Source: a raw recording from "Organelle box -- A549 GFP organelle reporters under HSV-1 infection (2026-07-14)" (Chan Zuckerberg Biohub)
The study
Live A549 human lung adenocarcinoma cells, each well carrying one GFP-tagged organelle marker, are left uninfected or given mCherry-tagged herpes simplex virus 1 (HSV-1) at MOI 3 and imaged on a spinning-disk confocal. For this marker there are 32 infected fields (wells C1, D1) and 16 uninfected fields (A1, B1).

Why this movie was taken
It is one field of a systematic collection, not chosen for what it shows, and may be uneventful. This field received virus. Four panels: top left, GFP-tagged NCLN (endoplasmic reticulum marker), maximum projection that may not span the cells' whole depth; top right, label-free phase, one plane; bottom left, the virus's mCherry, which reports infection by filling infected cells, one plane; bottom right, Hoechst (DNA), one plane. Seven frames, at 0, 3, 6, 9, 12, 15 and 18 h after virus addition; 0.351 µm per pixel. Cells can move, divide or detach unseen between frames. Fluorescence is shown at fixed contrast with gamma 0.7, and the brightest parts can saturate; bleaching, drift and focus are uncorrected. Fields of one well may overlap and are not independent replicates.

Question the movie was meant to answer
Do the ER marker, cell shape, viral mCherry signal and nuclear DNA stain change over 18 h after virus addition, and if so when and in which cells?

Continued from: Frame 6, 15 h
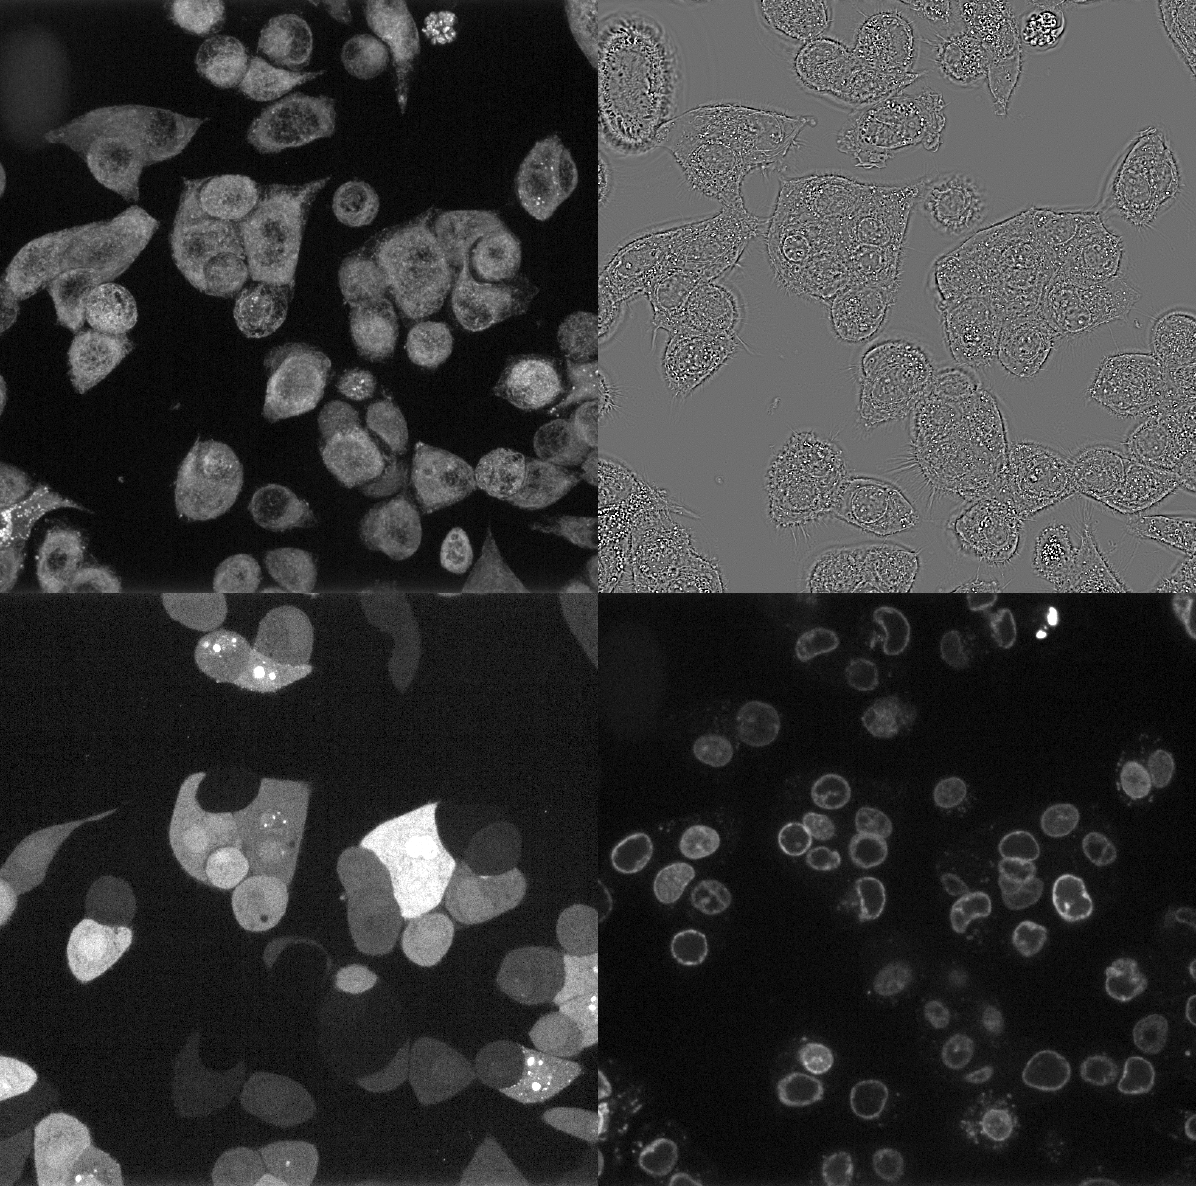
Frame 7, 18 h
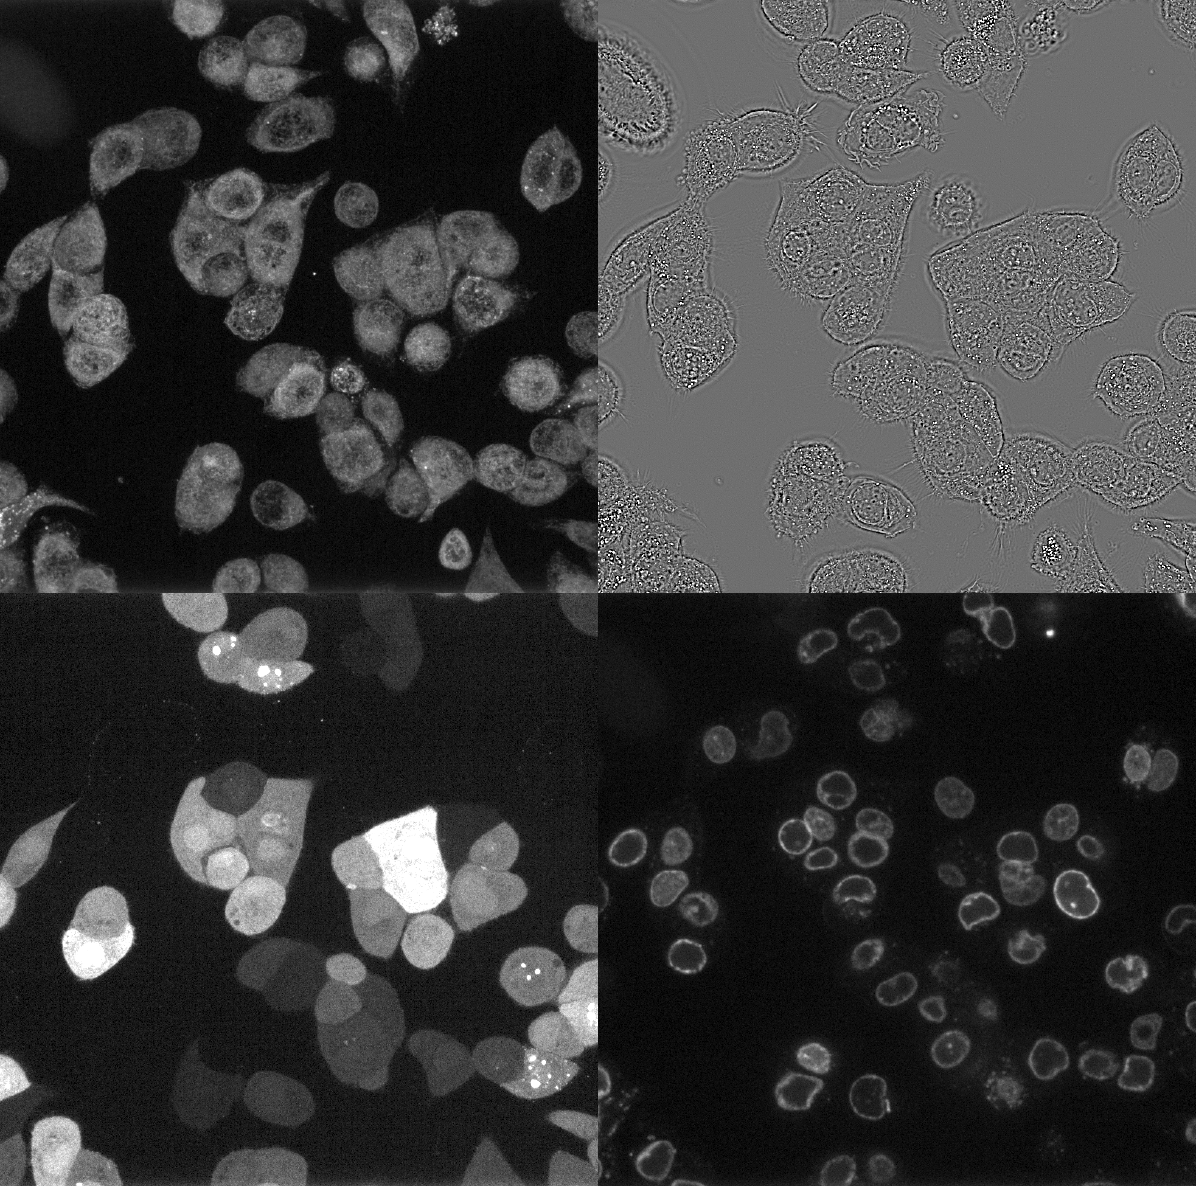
Most cells in the field now show viral expression, roughly 38 of 46 nuclei, and the rise since 15 h is mainly in brightness, not in new cells. The compact cell notched into the central cluster, rimmed and barely positive at 15 h, now has clear though still dim mCherry. Late responders in the right-hand and lower groups also brighten, while in one central-cluster nucleus separate mCherry foci have given way to a ring-like body, perhaps by merging within a replication compartment. Another cell at right has gained three bright foci.

The upper-left pair has retracted from its spread shape while still mCherry-negative, so contraction remains a poor marker of infection in a single cell. Faint mCherry specks line its margin and that of the isolated negative cell at right; they could be attached virus or debris.

The patchy, mCherry-negative round cell has become smoother again, so that NCLN pattern is reversible without detectable reporter. What persists is the loss of NCLN's nuclear shadow: signal over the nucleus now about equals that beside it, while uninfected cells still show nuclei at about half. This fits ER surrounding the nucleus in compact cells seen in projection, and need not mean ER has entered or broken into the nucleus.

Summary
HSV-1 turns the A549 nucleus into a site of viral replication while its gene products accumulate through the cell. At 0 h no cell showed mCherry; at 3 h one rounded cell was faintly positive, and another cell's nucleus was already hollow without clear reporter. About 10 nuclei lay in positive cells at 6 h, 23 at 9 h, 32 at 12 h and nearly 40 at 15 and 18 h, when gains were mainly in brightness. Hoechst was increasingly reduced to a rim in these cells, probably because growing replication compartments pushed host chromatin outward, as shown in other work (PMC6832731). The islands broke into compact groups by 6 h, before most cells showed mCherry, and cell cover fell from about 70% to below 40%, whereas three uninfected fields kept closing their gaps. As cells compacted, NCLN's dark nuclear shadow faded. Coarse or patchy NCLN appeared only in some cells, including a negative one. A few cells remained mCherry-negative with textured chromatin at 18 h.

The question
Yes for all four readouts, though the cause of the ER change is open. Viral mCherry is first detectable at 3 h in one cell and in about ten by 6 h, then spreads and brightens. Nuclear rims appear from 3 to 6 h and mainly in positive cells: about three-quarters of positive nuclei by 18 h, against about one of nine negatives. Cells contract and separate from 6 h, also in the two other infected fields examined but not in three uninfected ones, so this goes with infection even though individual mCherry-negative cells contract too. NCLN signal over the nucleus rises from about 0.6 of that beside it to about equal by 18 h, while uninfected cells stay near half; thicker ER over nuclei in compact cells is the likeliest reason. NCLN inside cells dims by about 45%, against 22 to 29% in uninfected fields, so bleaching alone is a poor explanation, but positive cells are no dimmer than negatives and rounded cells may extend beyond the projection, so ER loss is not shown.

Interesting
1. Chromatin displacement can precede detectable mCherry. The top cell's nucleus was hollow at 3 h with no clear reporter, and what is probably the same cell was among the brightest at 6 h. In the compact central-cluster cell, rim and faint reporter appeared in the same interval. Replication may outpace reporter maturation. Moderate confidence, as identity across 3 h is inferred; test with finer time sampling and ICP8 staining for replication compartments, with and without a viral polymerase inhibitor.

2. A few positive cells form bright mCherry foci. In the top doublet, fine specks at 12 h gave way to fewer, larger foci at 15 h, and one central nucleus shows a ring-like body at 18 h. In other work, small replication compartments coalesce into fewer, larger ones (PMC6832731); reporter aggregates are the alternative. The change is clear, its identity uncertain; test with faster 3D imaging and ICP8 and capsid staining.

3. Islands loosen before most cells show reporter. The contraction at 6 h includes many mCherry-negative cells, so it could reflect early infection below detection or signals from infected neighbours. Moderate confidence; test with UV-inactivated virus, conditioned medium and adhesion markers.

